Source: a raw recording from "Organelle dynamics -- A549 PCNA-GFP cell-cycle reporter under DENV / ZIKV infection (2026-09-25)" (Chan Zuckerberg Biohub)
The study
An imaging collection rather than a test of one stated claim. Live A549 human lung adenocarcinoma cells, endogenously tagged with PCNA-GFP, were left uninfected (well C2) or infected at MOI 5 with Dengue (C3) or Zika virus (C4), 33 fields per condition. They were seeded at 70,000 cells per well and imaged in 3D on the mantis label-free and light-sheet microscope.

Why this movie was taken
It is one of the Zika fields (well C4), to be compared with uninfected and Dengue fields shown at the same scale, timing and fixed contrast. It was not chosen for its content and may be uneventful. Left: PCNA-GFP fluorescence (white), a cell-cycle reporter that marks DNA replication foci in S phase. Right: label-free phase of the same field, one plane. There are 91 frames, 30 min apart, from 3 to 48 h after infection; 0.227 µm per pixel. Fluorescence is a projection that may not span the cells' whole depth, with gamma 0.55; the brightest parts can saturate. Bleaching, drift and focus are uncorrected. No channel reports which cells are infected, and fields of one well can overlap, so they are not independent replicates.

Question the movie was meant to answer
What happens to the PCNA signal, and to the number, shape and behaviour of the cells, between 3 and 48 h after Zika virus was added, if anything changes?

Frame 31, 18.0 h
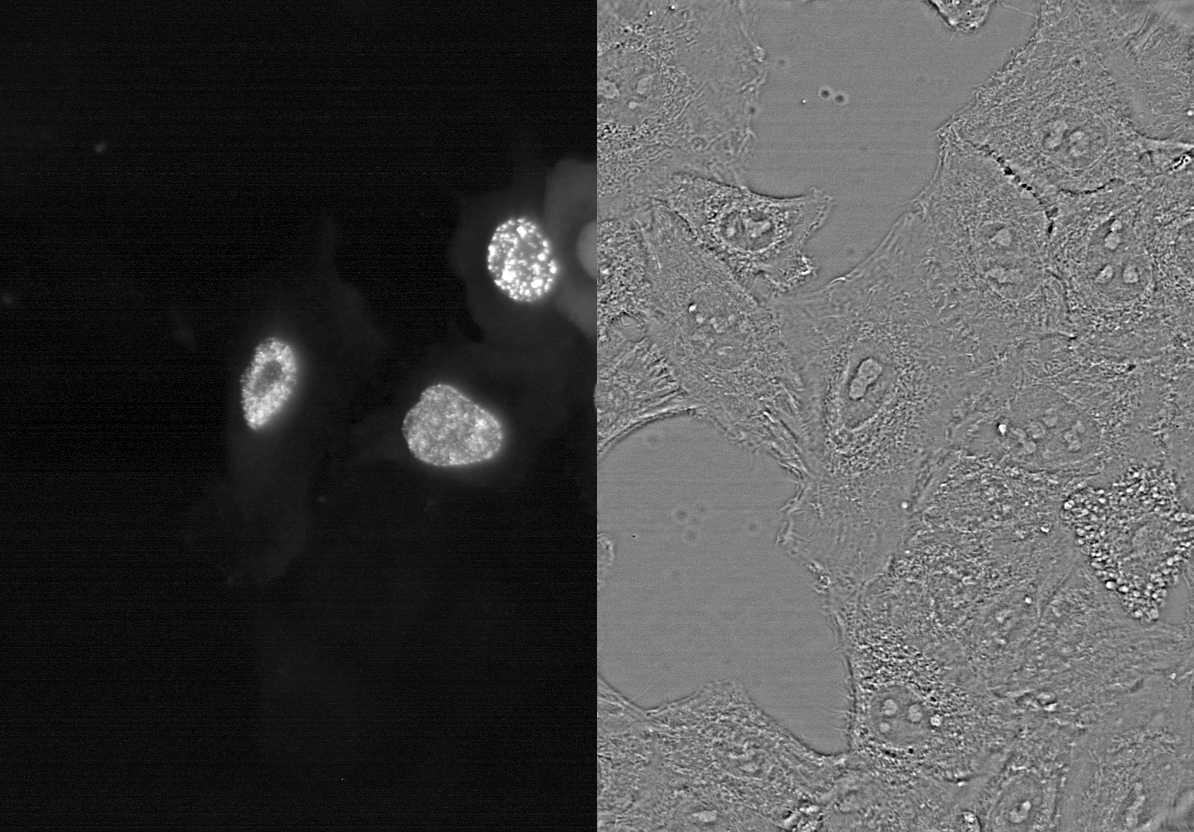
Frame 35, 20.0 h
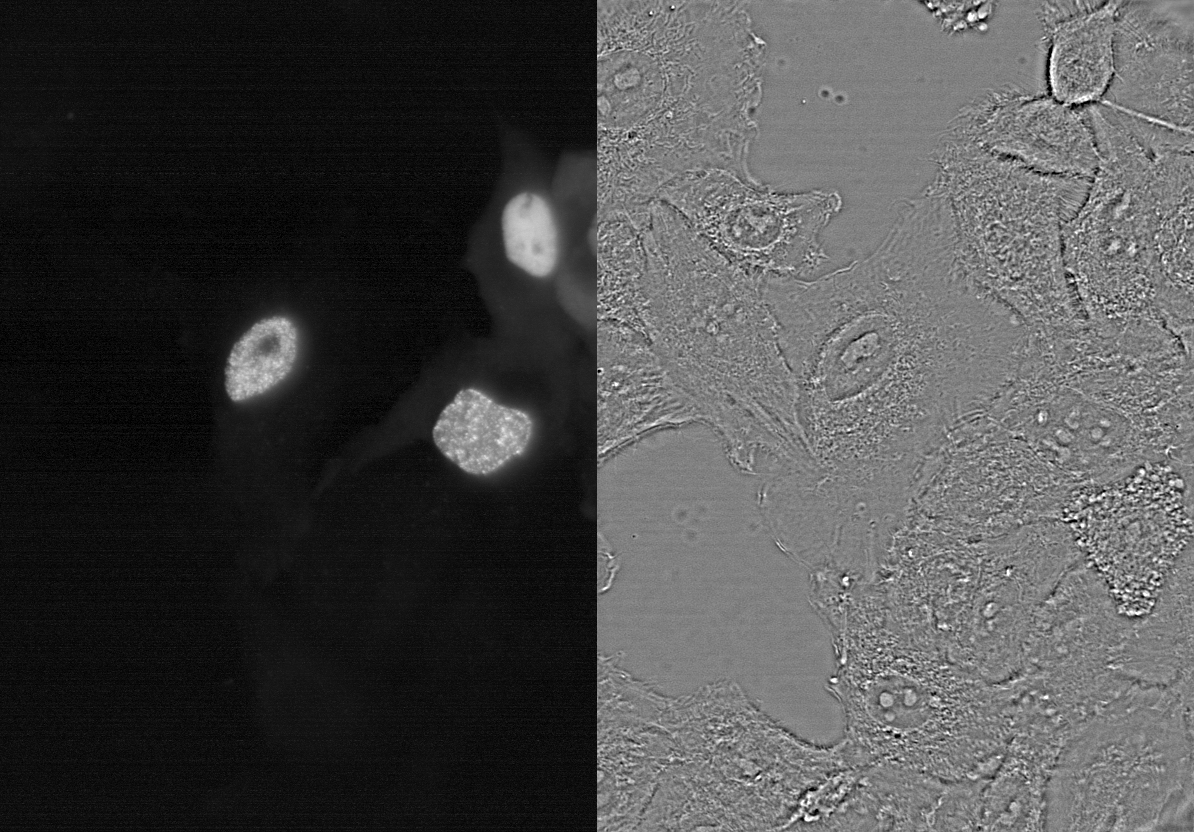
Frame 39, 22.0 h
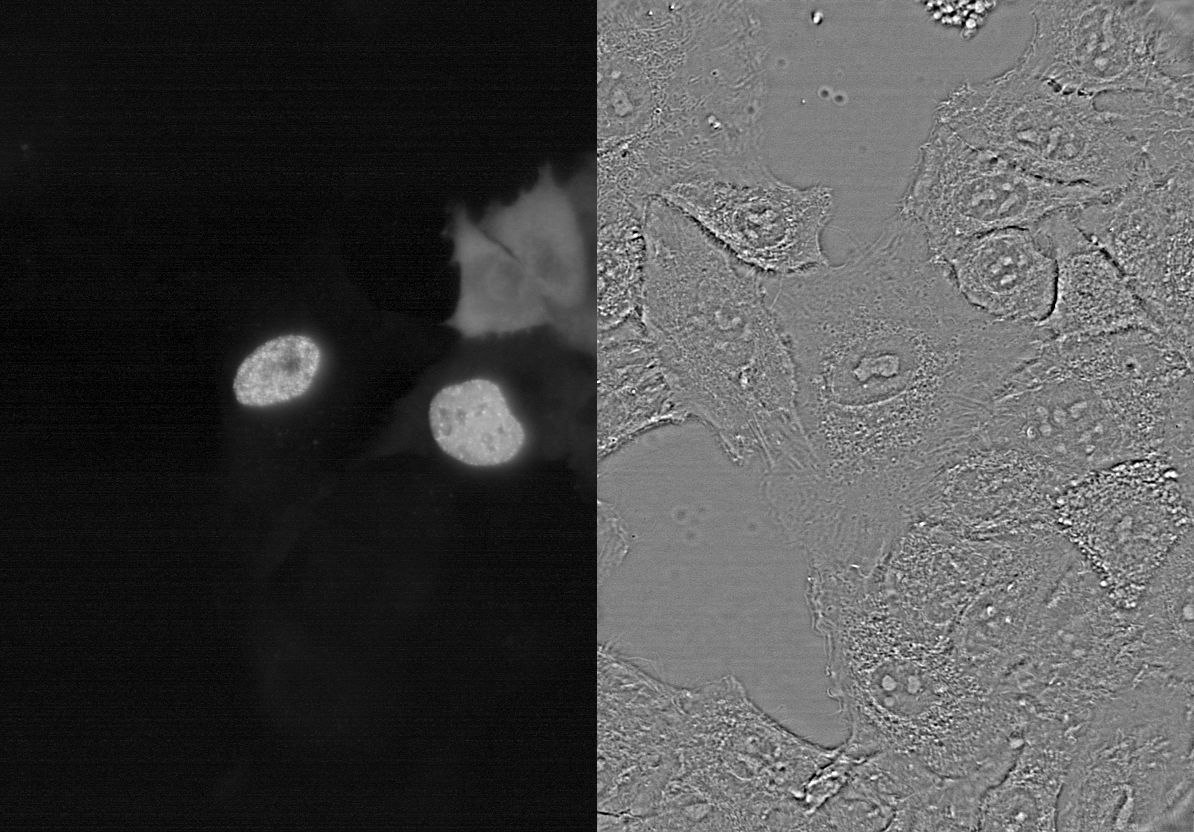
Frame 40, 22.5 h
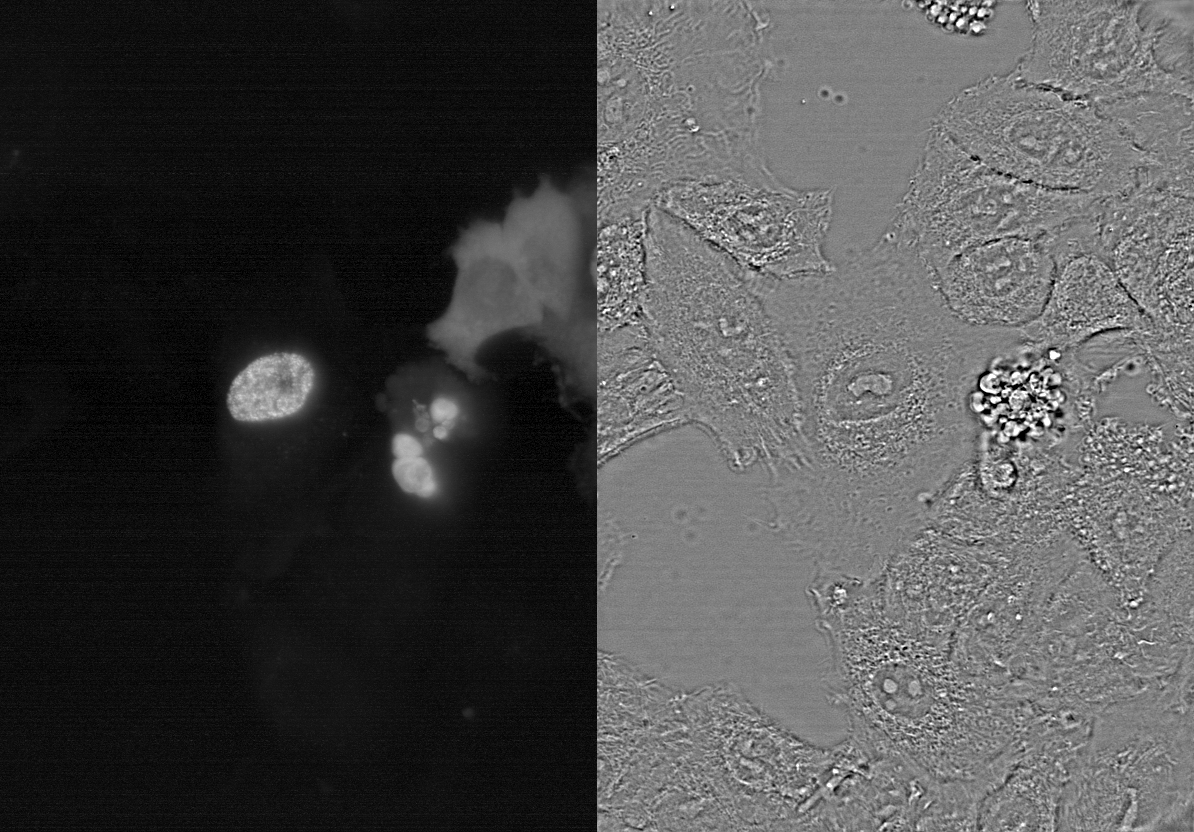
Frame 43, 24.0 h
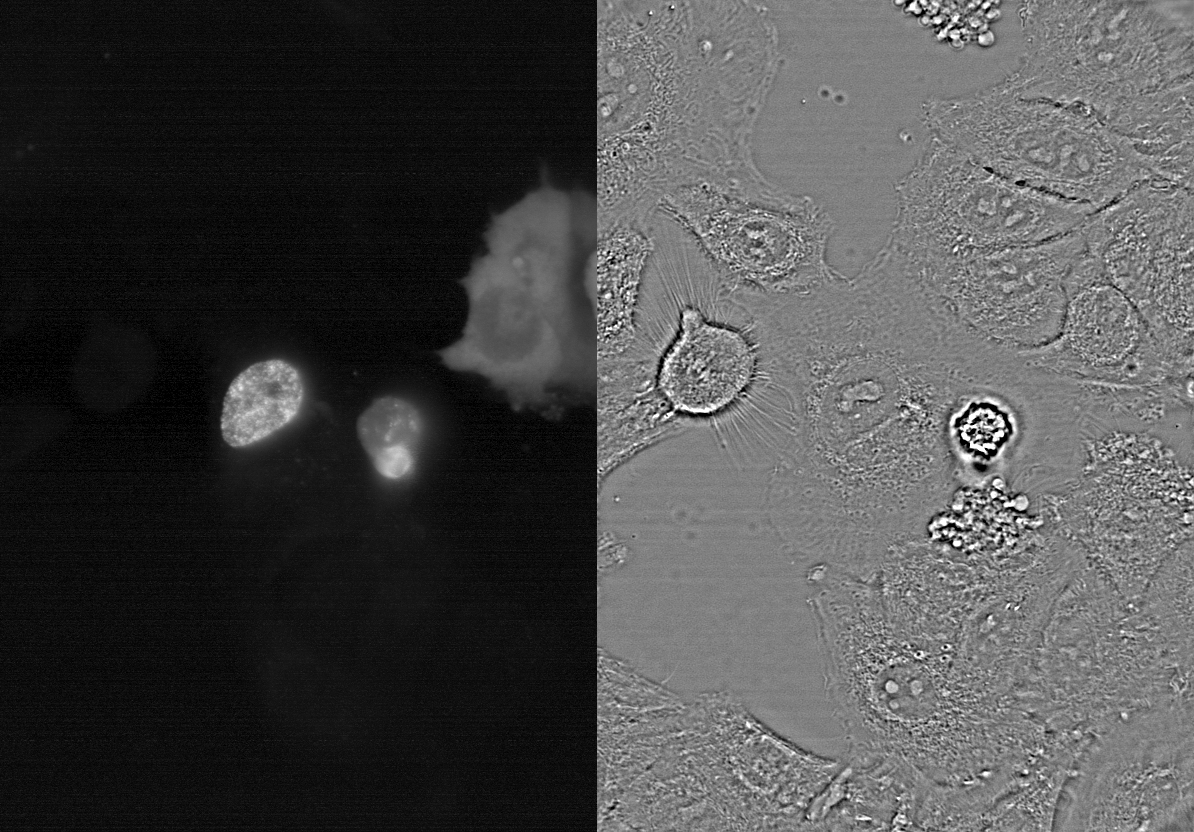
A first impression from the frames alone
The nucleus more than doubles in area while S phase stays in a fine-foci-plus-rim pattern. Seen: this nucleus grows from about 180 to 400 µm² over some 14 h while fine internal puncta and a sharp rim coexist from about 24 to 32 h. The neighbour went from 200 to 260 µm² and finished in about 11.5 h. The first daughter's nucleus also became large before it died. Inference: growth and replication timing seem uncoupled, as in replication stress with continued biosynthesis. Flattening of the nucleus could add area without adding volume.

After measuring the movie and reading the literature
A nucleus doubles in outline before cell death
In a Zika-exposed culture, one cell's nucleus more than doubled in outline while its DNA-copying marker stayed in a fine-dot-and-rim pattern, never showed the coarse late pattern seen in all seven uninfected nuclei followed to the end, and turned smooth half an hour before the cell collapsed; whether replication had really stalled is untested.

What could not be tested comes first: there is no nuclear volume, DNA-synthesis, DNA-content or infection measure, so a replication stall, true nuclear growth and a viral cause all remain untested.

A cell copying its DNA moves PCNA through a sequence: fine foci, fine foci with a bright rim, coarse clumps, then a smooth G2 nucleus. In seven uninfected nuclei followed through S phase, foci lasted 10.5-15.5 h, outline area rose 1.24-1.71 fold and levelled off, and all seven ended with coarse foci; one of these ends is less securely tracked.

The elongated cell of the Zika movie starts normally. Puncta appear at 17-17.5 h, and for about ten hours texture and total PCNA follow the control curves. Then it departs. Where control nuclei stop enlarging, this one continues at about 17 um2 per hour, from 169 to 399 um2 (2.36 fold), with fine foci and a rim. No coarse stage appears in consecutive frames 53-59. At 32.5 h the foci almost vanish; at 33 h the cell blebs and collapses. Threshold, edge sharpness and saturation do not explain the growth.

The first reading needs correction. The 15 h of foci is within the control range. The first daughter gained only about 1.5 fold, though it too went from fine foci to smooth and died half an hour later. That ending occurred in 2 of 7 Zika S phases followed to their end; the other five, including one cell that died a frame after smoothing, reached coarse foci.

The safest reading is that death overtook an unfinished S phase. A genuine late-S stall is possible but not shown: one uninfected nucleus turned coarse only at about 14 h, so this cell may have died before its switch. Flattening probably contributes to the area, since total PCNA is ordinary and the nuclear border fades in phase. Against simple flattening, mean signal did not fall between frames 50 and 57 while area rose by a quarter. The unknown projection leaves this open; projection can hide height but not create the wider outline.

Excess growth is one cell of three measured in Zika, all in one field; other Zika fields were only viewed. Uninfected fields kept cycling to 48 h.

The record reports none of this. The nearest opened paper shows low-dose hydroxyurea holding small foci for about 15 h without later stages; Zika disturbs the cell cycle in neural progenitors. What remains new is a single-cell description. Nuclear volumes, EdU and an infection marker would decide it.

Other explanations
1. True late-S stall with nuclear growth uncoupled from replication (the first reader's reading), 20%. For: no coarse stage by 15 h; constant growth rate; integrated signal rising with area in frames 50-57. Against: c8 became coarse only at about 14 h of a 15.5 h S phase, so A may simply have died before its switch; no synthesis or volume measure.
2. S phase ended nearly normally and the coarse stage fell between frames, with spreading, 10%. For: smooth frame 60. Against: the seven controls and neighbour keep CV above 0.3 for about 1-3 h; A has no such frame.
3. Cell-to-cell variability or a polyploid A549 cell, 17%. For: one cell; 5 of 7 followed Zika S phases reached coarse foci. Against: A starts small (169 um2); 2.36x against a control maximum of 1.71x.
4. Segmentation, focus, gain or projection artefact producing the growth, <3%. Thresholds, edge profiles and direct view exclude the first three; a projection can hide height but cannot create a wider sharp outline.
Cause is separate: virus, culture stress or light are not told apart. Uninfected fields kept cycling to 48 h under the same imaging, which argues against a general imaging effect.

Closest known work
Nearest: PMC3447815 (opened, passages), live endogenous PCNA imaging; low-dose hydroxyurea about doubles S phase (~15 h vs ~8 h) with small early-S-like foci and no ordered mid/late pattern. Same: fine foci for about 15 h without the later pattern. Differs: drug not virus; A acquires a rim; A's duration is not longer than its own controls; the passages read do not report nuclear area or death just after smoothing. Left as new: only the description of one Zika-exposed cell's 2.36x outline growth with that pattern.
PMC9093132 (opened, passages): Zika in neural progenitors causes DNA damage, no Chk1/Chk2 activation and unscheduled mitotic entry. Differs: mitotic catastrophe; other cell type.
PMC5133962 (not opened; abstract): Zika causes p53 activation, genotoxic stress, arrest and apoptosis in neural progenitors.
PMC7349056 (not opened; abstract): Zika-induced death in A549 cells; nothing on S phase in the abstract.
PMC7619400 (not opened; abstract): without the replication checkpoint S phase does not finish and cells die; a mechanistic lead only.

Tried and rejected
First segmentation gave no output; the second split nuclei by watershed; both replaced by a seeded tracker. It lost B's lobed nucleus, so B was re-measured with a looser opening. Rejected: prolonged S phase as the abnormality (15 h within controls); daughter B as a second case of excess growth (about 1.5x); a rule that dying S-phase cells skip the coarse stage (a dying cell in 0031 reached it; an edge-cut nucleus in 0398 dimmed and regained texture). Tracks z1 (7 missing frames, merged first object) and z2 (start unseen) are not used for growth; c2/c11 are one nucleus tracked twice that leaves the field; c5 starts in S; c7's end was not captured as S exit by the CV cut-off, so none of these counts among the seven.

